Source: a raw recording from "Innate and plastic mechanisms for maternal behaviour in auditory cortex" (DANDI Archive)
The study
Isolated mouse pups emit ultrasonic distress calls, and virgin females co-housed with a mother and litter can learn to retrieve them. The authors imaged calcium in excitatory or inhibitory auditory cortex neurons of females with different pup experience while playing pure tones, recorded pup calls, or calls morphed in tempo. The collection was made to ask how much cortical sensitivity to pup calls is innate and how experience and oxytocin shape it.

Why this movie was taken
It samples excitatory neurons in the right auditory cortex of a pup-experienced (co-housed) virgin female, mouse EV123 (C57BL/6), in vivo, during prototypical calls, those with the most common interval between syllables. File notes list three prototypes (71b, j6a, 61f); sound times are not stored. One grey panel: a cell brightens as calcium rises with firing; the indicator is not named. Excerpt of raw frames 463-696 of 1220, about 0.26 s apart, 0 to 58.62 s. A 5-frame running mean (1.3 s) and spatial smoothing blur brief events; fine flicker is photon noise. Motion and bleaching are uncorrected, contrast is fixed, scale is unknown, and the picture may be rotated or mirrored.

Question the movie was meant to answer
Do excitatory neurons in this field change brightness while prototypical pup calls are played, and if so which cells, when and how consistently?

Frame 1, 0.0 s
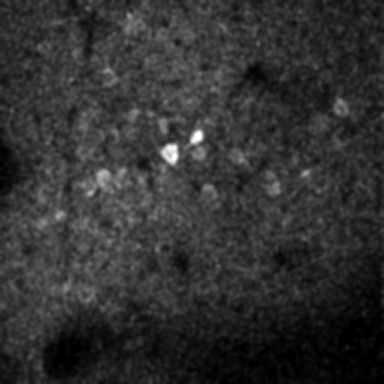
This patch of auditory cortex holds excitatory neurons whose cytoplasm contains a calcium indicator, so each cell body reports its recent spiking. Sound reaches these cells through the thalamus and through other cortical neurons. When a neuron fires, voltage-gated channels admit calcium, which pumps and exchangers clear over hundreds of milliseconds to seconds, so a short burst should appear as a quick rise and slower fall. Local inhibition normally keeps such firing sparse. The experiment asks which neurons respond to pup calls of typical tempo in a female that has lived with pups, where experience may have tuned the circuit.

At this moment most neurons sit near a low calcium baseline: their somata are faint rings around darker nuclei, which the indicator seems largely to avoid, set in a weak haze of dendrites and axons. Dark gaps are probably blood vessels, which lack indicator. Two neighbours are far brighter, one a roughly triangular soma with a dimmer centre, the other a smaller body that gives off a thin process. They may be firing, or they may simply hold more indicator or chronically high calcium; one frame cannot separate these. A rise and decay would favour firing, but linking it to calls would need the missing sound times.

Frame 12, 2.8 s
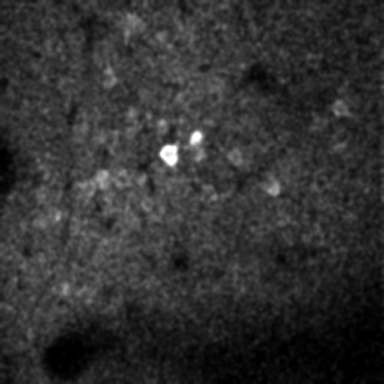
The triangular neuron has very probably just fired a burst. Its soma dims over the first second or so, stays low until about 2.0 s, then brightens steeply by 2.8 s to at least 40% above that low level and beyond where it started. The initial fall is calcium being cleared, presumably after earlier spikes; the later rise fits new calcium entry outpacing the pumps. The cytoplasm brightens right around the still dimmer nucleus, and a short stub of process shows at one corner, as expected if calcium rises throughout the cell.

The tissue slides sideways slightly but the static somata keep their contrast, so refocusing is a poor explanation. The flickering outlines of dim cells are within photon noise.

A second, tiny structure is also active: a small bright spot far from the pair, seen at the start, fades into the haze within about 1.5 s. It is probably a stretch of dendrite or axon clearing calcium, since no other structure fades with it. The bright neighbour stays near the display ceiling, so small changes there would be hidden. No field-wide rise accompanies the burst, so activity looks sparse. Whether a call drove it cannot be told without sound times.

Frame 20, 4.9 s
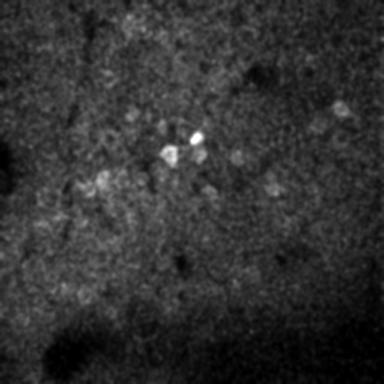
The triangular neuron is now clearing the calcium from its burst, which completes a rise and fall and strengthens the case for spiking. Its soma is brightest at about 3.3 s, holds near the display ceiling until about 3.6 s, then dims steadily. By 4.9 s it is again a grey cytoplasmic ring around a darker nucleus. Pumps and exchangers are probably removing calcium faster than any remaining spikes admit it, while the indicator releases the ion at its own pace. Clipping hides the true peak and averaging stretches the time course, so the plateau cannot show whether firing continued.

The neighbour stays bright throughout and the faint somata keep their overall contrast, so the fall belongs to one cell rather than to a loss of signal or focus across the field. The neighbour's persistence fits high indicator or chronically raised calcium, though clipping could mask firing. A faint soma beyond the pair is also at its brightest near 3 s, but too weakly to separate from noise. No other neuron shows a clear transient.

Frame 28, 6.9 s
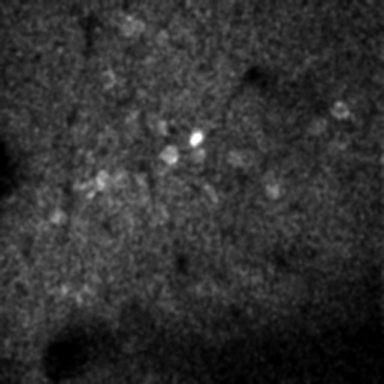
The triangular neuron is still clearing calcium from its burst. Between 4.9 and 6.9 s its soma loses brightness smoothly, with no second rise to suggest new spikes. The slow tail is what pumps, exchangers and an indicator that lets go of calcium gradually would produce. Its nucleus becomes harder to see and its corners look rounder as it dims, but in a cell this dim such detail is close to photon noise, and the somata elsewhere keep their positions and most of their contrast, so there is no need to invoke a new depth.

The surrounding neuropil, the mesh of dendrites and axons, changes slightly too: its glow is highest near 5.1 s and falls by about 5% to 6.7 s across the field. That could be a small shared drop in network activity, but slight tissue motion or an instrument fluctuation could do the same. The clipped neighbour remains uninformative, and no other soma shows a clear calcium transient.

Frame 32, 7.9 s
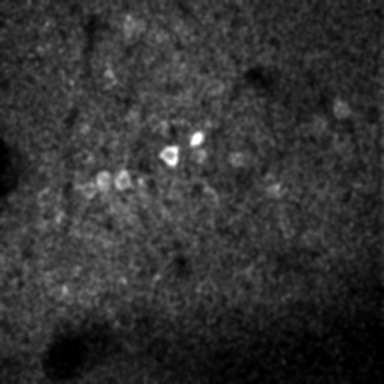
Two excitatory neurons now fire within a fraction of a second of each other. The triangular neuron, still grey at 7.2 s, climbs steeply from 7.4 s and its cytoplasm reaches the display ceiling by 7.9 s, leaving the nucleus darker. Spikes opening calcium channels would fill the cytoplasm first in this way.

A second neuron, a small triangular soma in the distant cluster, stands out from the haze by 7.2 s, and by 7.9 s is nearly 60% brighter than at 6.9 s, with a darker nucleus and a thin process, probably a dendrite carrying the same calcium signal. Soma and dendrite brightening together fit a burst of spikes. The static somata across the field neither gain nor lose contrast over this second, so a change of depth is an unlikely cause of either rise.

Two tiny spots far from both cells also brighten at about 7.9 s, perhaps neurites of these or other neurons. Neurons that share input can fire together, but one coincidence could be chance, and whether a call drove either cell remains unknown.

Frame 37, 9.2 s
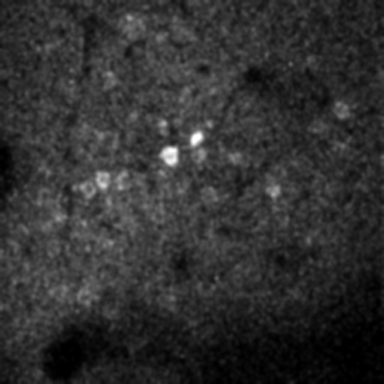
The two active neurons now part ways. The triangular neuron keeps high calcium: it peaks at about 8.4 s and is only slightly dimmer by 9.2 s, while its nuclear region catches up with the cytoplasm. Calcium or signal spreading inward could cause that evening-out, but noise and clipping near the ceiling could too. Its plateau suggests spikes that went on longer, or a larger calcium load to clear.

The small triangular neuron in the cluster peaks at about 8.2 s, drops quickly by 8.4 s, then lingers some 15% above its earlier level to 9.2 s as its process is lost. A fast fall followed by a slow tail fits a brief burst being cleared, with averaging over 1.3 s sharpening and stretching its edges. The two somata beside it seem to sharpen into rings, but their brightness stays within photon noise, so they are not evidence of firing or of a new depth. No wider population response appears, and call timing remains unknown.

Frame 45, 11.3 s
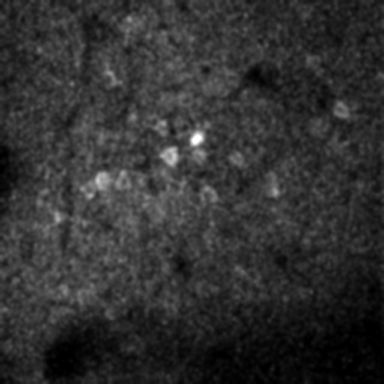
The triangular neuron is clearing the calcium from its second burst. Its soma stays bright until about 9.5 s, then fades steadily to mid-grey by 11.3 s with no new rise, as expected when pumps and exchangers outpace calcium entry. Its outline is much as at 7.9 s, yet its cytoplasm is far dimmer; similar views of one cell at such different brightness mean a real calcium rise and fall.

The small triangular neuron in the cluster finishes its own recovery, reaching its earlier level by about 11.0 s, and is just beginning to brighten again at 11.3 s. The rings that seem to fill in or open beside it stay within photon noise. A faint soma far from the pair brightens by about a quarter near 10.2 s, only just above noise, so it may or may not have fired. At least two neurons have therefore been active in this field so far, each on its own time course, with no evidence yet tying either to calls.

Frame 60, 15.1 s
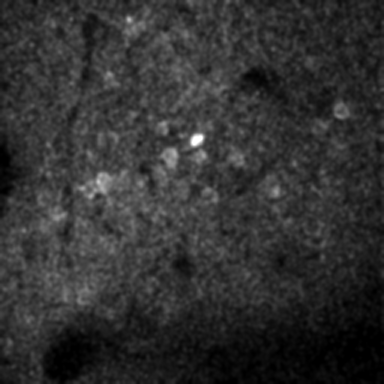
The small triangular neuron in the cluster fires a second burst, about four seconds after its first, while the large triangular one returns toward baseline. The small soma brightens from 11.3 s and peaks at about 12.3 s, some 70% above its level at 11.0 s and slightly brighter than in its first burst. Its ring of cytoplasm and a thin process, probably its dendrite, light up again as they did then. The same cell and dendrite brightening twice, while neighbouring somata hold steady, is strong evidence for calcium entry during spiking.

It fades to about 615 of its peak 940 units by 13.6 s and sinks into the haze by 15.1 s, as clearance predicts. One faint soma between the triangular neuron and the far side of the field gains about a quarter around 11.8 s and is back by 12.8 s; it may have fired too, but lies much closer to noise. The large triangular neuron keeps dimming and levels off after about 13 s without a new burst, so the two neurons are not locked together. Activity remains sparse, and call timing remains unknown.

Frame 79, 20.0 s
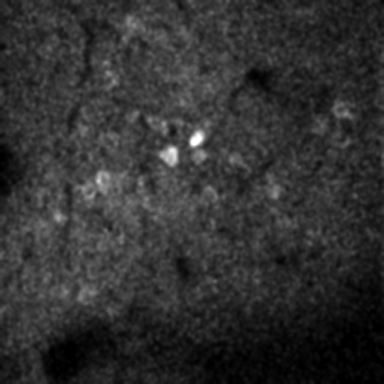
The triangular neuron is probably entering a third calcium rise, slower than the first two. Its soma stays at a low, steady grey until about 17.4 s, then climbs in two steps: a small one by 18.4 s, a pause, and a larger one from 19.2 s that is still under way at 20.0 s, about 45% above the quiet level. A stepped rise over two to three seconds could come from spikes spread out in time, each adding calcium before pumps clear the last. Its pointed corners become easier to see as it brightens, which follows from the stronger signal and does not require refocusing, since the other somata keep their contrast.

The faint ring that seems to sharpen in the distant cluster, and the small soma beside the clipped neighbour that looks brighter near 17 s, stay within photon noise and are not convincing firing. The triangular cell's rises are unevenly spaced, about 5 and then 11 s apart, which neither supports nor excludes call-driven firing.

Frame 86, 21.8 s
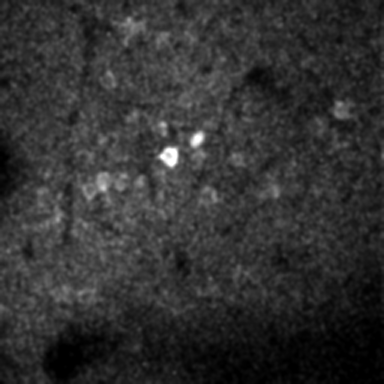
The triangular neuron has very probably fired a new, stronger burst. Its slow rise tops out at about 20.2 s and slips back by 21.0 s, a modest bout of firing being cleared. From 21.2 s its cytoplasm then climbs steeply to the display ceiling by 21.8 s, while the ringed outline changes little. Spikes opening many calcium channels in quick succession explain such a rise, and a slower bout just before it suggests that the cell was already being driven or was unusually excitable. The nuclear region lightens too, from blurred cytoplasmic signal or calcium spreading inward.

The surrounding somata hold their contrast, so the burst does not come from a change of depth. Two faint somata that seem to emerge beside the distant cluster around 21.0 s do not rise above photon noise. No other neuron shows a comparable rise, so the burst looks specific to this cell, with its trigger unknown.

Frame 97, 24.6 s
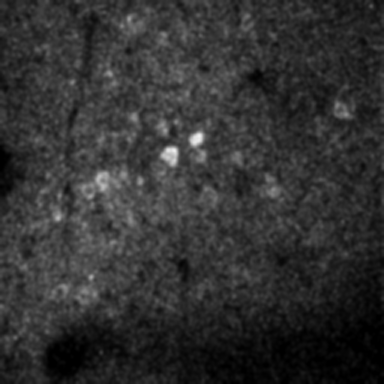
The triangular neuron is clearing the calcium from its strong burst. Calcium keeps rising just past 21.8 s, so that around 22.3–22.5 s even the nuclear region reaches the display ceiling. The cytoplasm then dims from about 23.0 s through 24.1 s while the pointed outline changes little, and levels off at a raised grey to 24.6 s. Much of the measured rise is lost within about 1.5 s, as expected when pumps and exchangers outpace entry, although clipping hides when the decline began. The pause in the decline could mean that a few spikes are still adding calcium.

The bright neighbour drops slightly below the ceiling between about 23.8 and 24.6 s. The dip is small and lasts about one averaging window, so a brief jolt of that spot is as likely as a fall in its calcium. Elsewhere the rings that seem to sharpen or fade stay within photon noise. At 24.6 s a faint outline is just appearing at the field's edge, far from the pair; no other soma shows a clear transient, so activity stays sparse.

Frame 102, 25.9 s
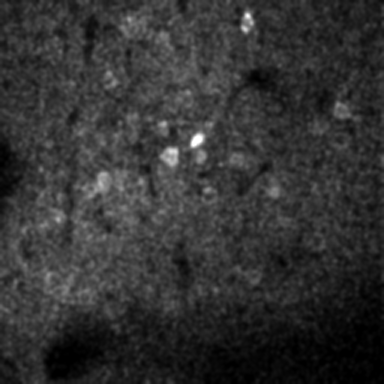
A further excitatory neuron, near the edge of the field and far from the triangular one, fires a burst. Its soma is only a faint outline at 24.6 s, brightens from 24.8 s and reaches about two and a half times its resting level by 25.9 s, with patchy cytoplasm around a darker centre. No other soma near or far rises with it and the rest keep their contrast, so calcium entry during spiking explains it far better than a new depth.

At nearly the same time the whole neuropil brightens by about 4%, peaking near 25.6 s in every part of the field. That fits a brief volley of input filling many dendrites and axons with a little calcium, as a sound could evoke, though a small instrument fluctuation or movement cannot be excluded for so slight a change. The edge neuron may be the cell that this shared input pushed to fire.

The triangular neuron keeps clearing calcium slowly and does not join. The bright neighbour returns to the display ceiling.

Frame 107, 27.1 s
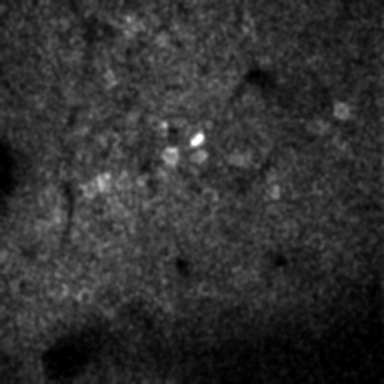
The edge neuron clears the calcium from its brief burst. Its soma is still bright at 26.1 s, dims through 26.4 and 26.6 s, and by 27.1 s has almost vanished into the haze. It vanishes because at rest this cell is barely brighter than the neuropil around it, not because it leaves the focal plane: the other somata keep their places and contrast. The fall takes about as long as the averaging window, so the real decline may have been faster, pointing to a short bout of spikes rather than sustained firing.

The neuropil falls back too, from its peak near 25.6 s to about 2% below its usual level by 27.1 s. A dip after a shared rise could reflect inhibition or synaptic depression after a volley of input, or only a passing change in the optics.

The triangular neuron continues its slow calcium clearance through the same second. Cell outlines in the distant cluster flicker within photon noise, and no neuron shows a convincing new transient.

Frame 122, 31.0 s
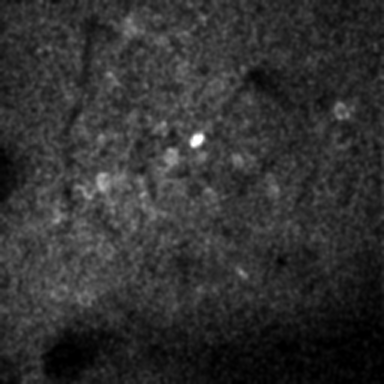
The triangular neuron fires a weak bout and then returns toward low calcium. Its cytoplasm brightens by nearly 20% from 27.1 to 28.4 s, then falls back by about 29.2 s and fades on to a low level by 31.0 s. The rise is small beside the earlier bursts but well above the cell's noise, and the rest of the field keeps its contrast, so a few spikes explain it better than refocusing.

A zigzag line beside the main soma of the distant cluster is traceable by 29.7 s, but it lies where a neighbouring cell's faint cytoplasm sits and does not exceed photon noise. A small spot far from the triangular cell brightens near 28.4 s for about a second, perhaps a neurite.

From about 31.0 s a short streak on the far side of the triangular neuron brightens, and several small segments between that neuron and the cluster begin to brighten with it. Structures so thin, rising together, are probably branches of one neuron's dendrite or axon taking up calcium. No cell body has risen with them so far.

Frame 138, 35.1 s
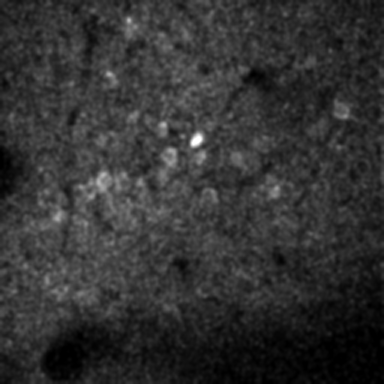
A scattered set of thin neurites fills with calcium and clears it together. The short streak, several small segments between the triangular neuron and the distant cluster, and another farther off are brightest at about 31.7 s, some segments by more than half, and are back to the haze by about 33.3 s. Rising and falling in step over such distances, they are most likely branches of one neuron's dendritic or axonal tree carrying the same spikes, with a cell body that lies outside the imaged plane. Several neurons sharing one input could look similar. A passing change of depth is less likely, because the somata around them hardly change.

The triangular neuron meanwhile rests near its low calcium baseline, staying modestly grey to 35.1 s. Some segments lie just below its lower corner, but its soma does not brighten with them, so they probably belong to another cell. The ring that seems to close and break in the cluster is within photon noise. No somatic population response appears.

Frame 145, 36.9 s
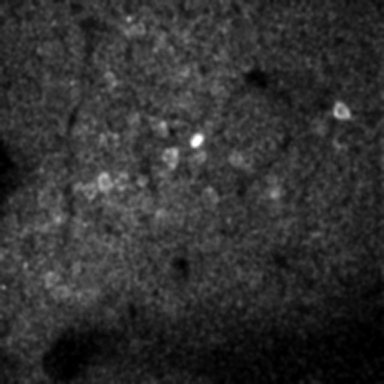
An excitatory neuron near the edge of the field, on the far side of the clipped neighbour from the triangular cell, begins to fire. Its soma is a faint ring until about 35.6 s, then brightens abruptly from 35.8 s and by 36.9 s is a strong ring around a dark nucleus, about 50% above its resting level. Calcium entering the cytoplasm during spiking produces this pattern, and the sharper outline follows from the stronger signal. A faint soma near the large dark gap also gains about a third by 36.3 s, closer to noise.

The neuropil brightens by about 3% across the field, peaking near 35.6 s, some ten seconds after the similar rise near 25.6 s, and the other edge neuron that fired then gives a weak flicker at about 36 s. A recurring shared input, such as a sound, would tie these together, but movement or an instrument fluctuation could mimic so small a rise.

The triangular neuron shows no new burst. The rings that appear to open in the distant cluster stay within photon noise.

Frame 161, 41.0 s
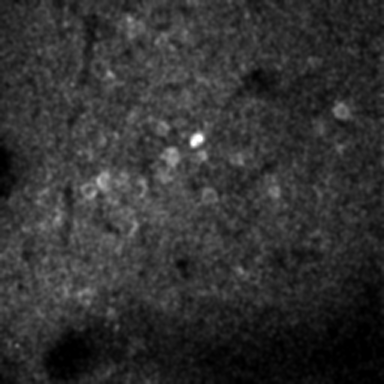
The edge neuron is clearing calcium after a brief bout of firing. Its cytoplasm dims quickly from 36.9 to 38.1 s and then slowly to near its resting level by about 40.5 s, while a ring around a dark nucleus remains throughout. This is the fast rise and slower fall expected when entry stops and pumps and exchangers catch up, and the long tail suggests a larger calcium load than a spike or two. The neighbouring tissue keeps its contrast, so depth is not needed to explain the fall.

The neuropil dips about 3% below its usual level near 37.5 s before recovering, much as it did after its earlier rise.

By 41.0 s a faint patch beside the triangular neuron's lower corner and several thin segments nearby start to brighten together, where neurites lit up about ten seconds before. They are probably the same dendrite or axon branches taking up calcium again. The triangular neuron itself stays modestly grey, with no new burst. Changes of outline in the distant cluster are within photon noise.

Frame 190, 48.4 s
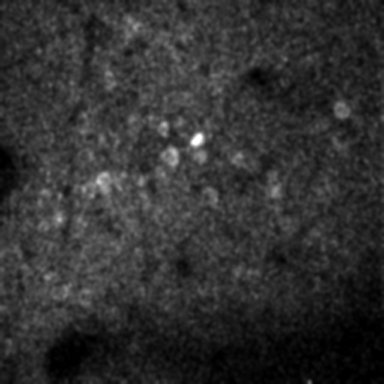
The same scattered neurites fire again. The streak and the string of small segments between the triangular neuron and the distant cluster peak at about 41.7–42.2 s, on average some 85% above their level before the rise, and are gone by about 43.5 s. They occupy the same places as in the event near 31.7 s, about ten seconds earlier, and most are brighter. Repeated joint activation is hard to explain by the plane cutting across unrelated processes; one neuron's dendrite or axon, its soma outside the plane, probably carried both bouts.

A small bright body beside the large dark gap at the field margin rises with them, more than doubling by 41.7 s, but clears much more slowly, over three to five seconds. It did not light up in the earlier event, so it is probably a different cell or branch.

The triangular neuron brightens only slightly near 41.7 s, when light from the segments below it may contribute, and again by about 15% near 46.6 s, perhaps from a few spikes. The edge neuron stays near baseline. No somatic population response is visible.

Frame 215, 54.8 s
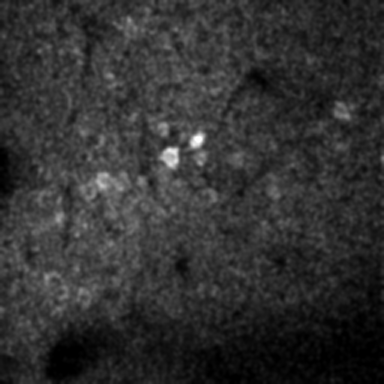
The triangular neuron has begun its first strong burst since about 22 s. Its soma stays modestly grey through 51.7 s, brightens by about a fifth by 52.7 s, slips back by 54.3 s, then climbs steeply so that by 54.8 s its cytoplasm is near the display ceiling. The small step is well above the cell's noise and is probably a few spikes; the steep climb fits a rapid burst admitting calcium faster than pumps can clear it. As near 20 s, a weak bout precedes the strong one by about two seconds, which hints that the cell's drive or excitability builds before it bursts, though two examples prove little.

The nuclear region lightens with the cytoplasm and the pointed corners stand out because the cell is brighter. Somata elsewhere keep their overall contrast, so refocusing is an unlikely cause. In the distant cluster the changing rings stay within photon noise. A faint soma near the large dark gap brightens by about a quarter near 54 s, too weakly to be sure that it fired. No other neuron clearly joins, and the trigger remains unknown.

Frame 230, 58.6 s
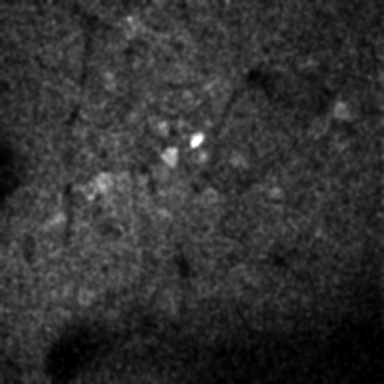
The triangular neuron completes another calcium rise and fall. Calcium climbs until even the nuclear region reaches the display ceiling, peaking at about 55.8 s; the soma then loses about half of its visible rise within a second or so and reaches mid-grey by 58.6 s, as expected when pumps and exchangers overtake entry.

A soma at the field margin, beyond the clipped neighbour, fires as well. It brightens from about 55.3 s, peaks near 56.1 s at about twice its resting level as a ring with a tapering process, and fades by 57.1 s. It is the edge neuron that fired near 25.9 s, and this second brief burst at the same place, with the other somata unchanged, makes drift an unlikely cause.

The neuropil also brightens by about 3%, peaking near 56.1 s and dipping afterwards, as it did near 25.6 and 35.6 s. These rises fall on multiples of about ten seconds, and the edge neuron's two bursts coincide with two of them. That spacing suggests a repeated shared input, possibly the calls, but without sound times call-driven firing is not shown. The triangular neuron's bursts mostly fall at other moments.

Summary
Excitatory neurons in auditory cortex admit calcium when they spike and then pump it out, so the indicator turns firing into a quick rise and slower fall. Most somata here stay near a low baseline, as expected of a sparse code. One triangular neuron dominates. Already bright at 0.0 s, it dims, bursts at about 2.3–3.3 s and 7.4–8.4 s, has a slower rise to 20.2 s, bursts strongly at 21.2–22.5 s, and does so again at 54.8–55.8 s, with weak rises near 28, 46 and 52.7 s. Other cells fire too: a small soma in the distant cluster twice (7.2–8.2 and 11.5–12.3 s), one edge neuron twice (25.9 and 56.1 s) and another once (35.8–36.9 s). A scattered set of neurites lights up together near 31.7 and 42 s. The neuropil brightens by 3–4% near 25.6, 35.6 and 56.1 s. An adjacent cell stays near the display ceiling almost throughout. The tissue slides sideways slightly early on, but static somata keep their contrast, so focal drift explains little; flickering outlines are mostly photon noise.

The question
The movie answers this partly. At least four excitatory neurons change brightness in a way best explained by calcium entry. The triangular neuron's bursts are about 5, 14 and 33 s apart and mostly follow no regular schedule. The neuropil, however, repeats its small rises on a cycle of about 10.2 s, and one edge neuron bursts on two of the six cycles and flickers on a third. The same cycle, at the same frame of the recording, appears in another mouse hearing prototypical calls (a pup-naive one) and more weakly in a second recording of this mouse, which suggests a trial schedule. Sound times are missing, so calls, sound-triggered movement and instrument fluctuations cannot be separated, and consistency per call cannot be given. Clipping, averaging and noise could hide weak responses.

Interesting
1. The edge neuron bursts with the shared neuropil rise, while the triangular neuron mostly bursts at other times. The first may be call-driven and sparse, the second spontaneous or selective for a few calls. In trained mice, about 5% of layer 2/3 auditory neurons burst reliably to a learned sound [PMC7459331]. The timing is fairly sure, the cause a guess. Logged sound times, silent trials and many repeats would test it.

2. Separate thin segments light up together twice, about ten seconds apart, without a visible soma. They are probably one neuron's dendrite or axon whose cell body lies out of plane. The repetition is clear, the identity is not. Imaging several depths at once, or filling a single cell, would show whether they join.

3. The neighbouring cell stays very bright and shows no clear dark nucleus. Indicator may have filled its nucleus, and nucleus-filled neurons respond less in other cortex [PMC9699699], or its calcium may be chronically high. The persistence is clear, the cause a guess. Unclipped imaging, a calcium-independent marker and targeted electrical recording would test this.

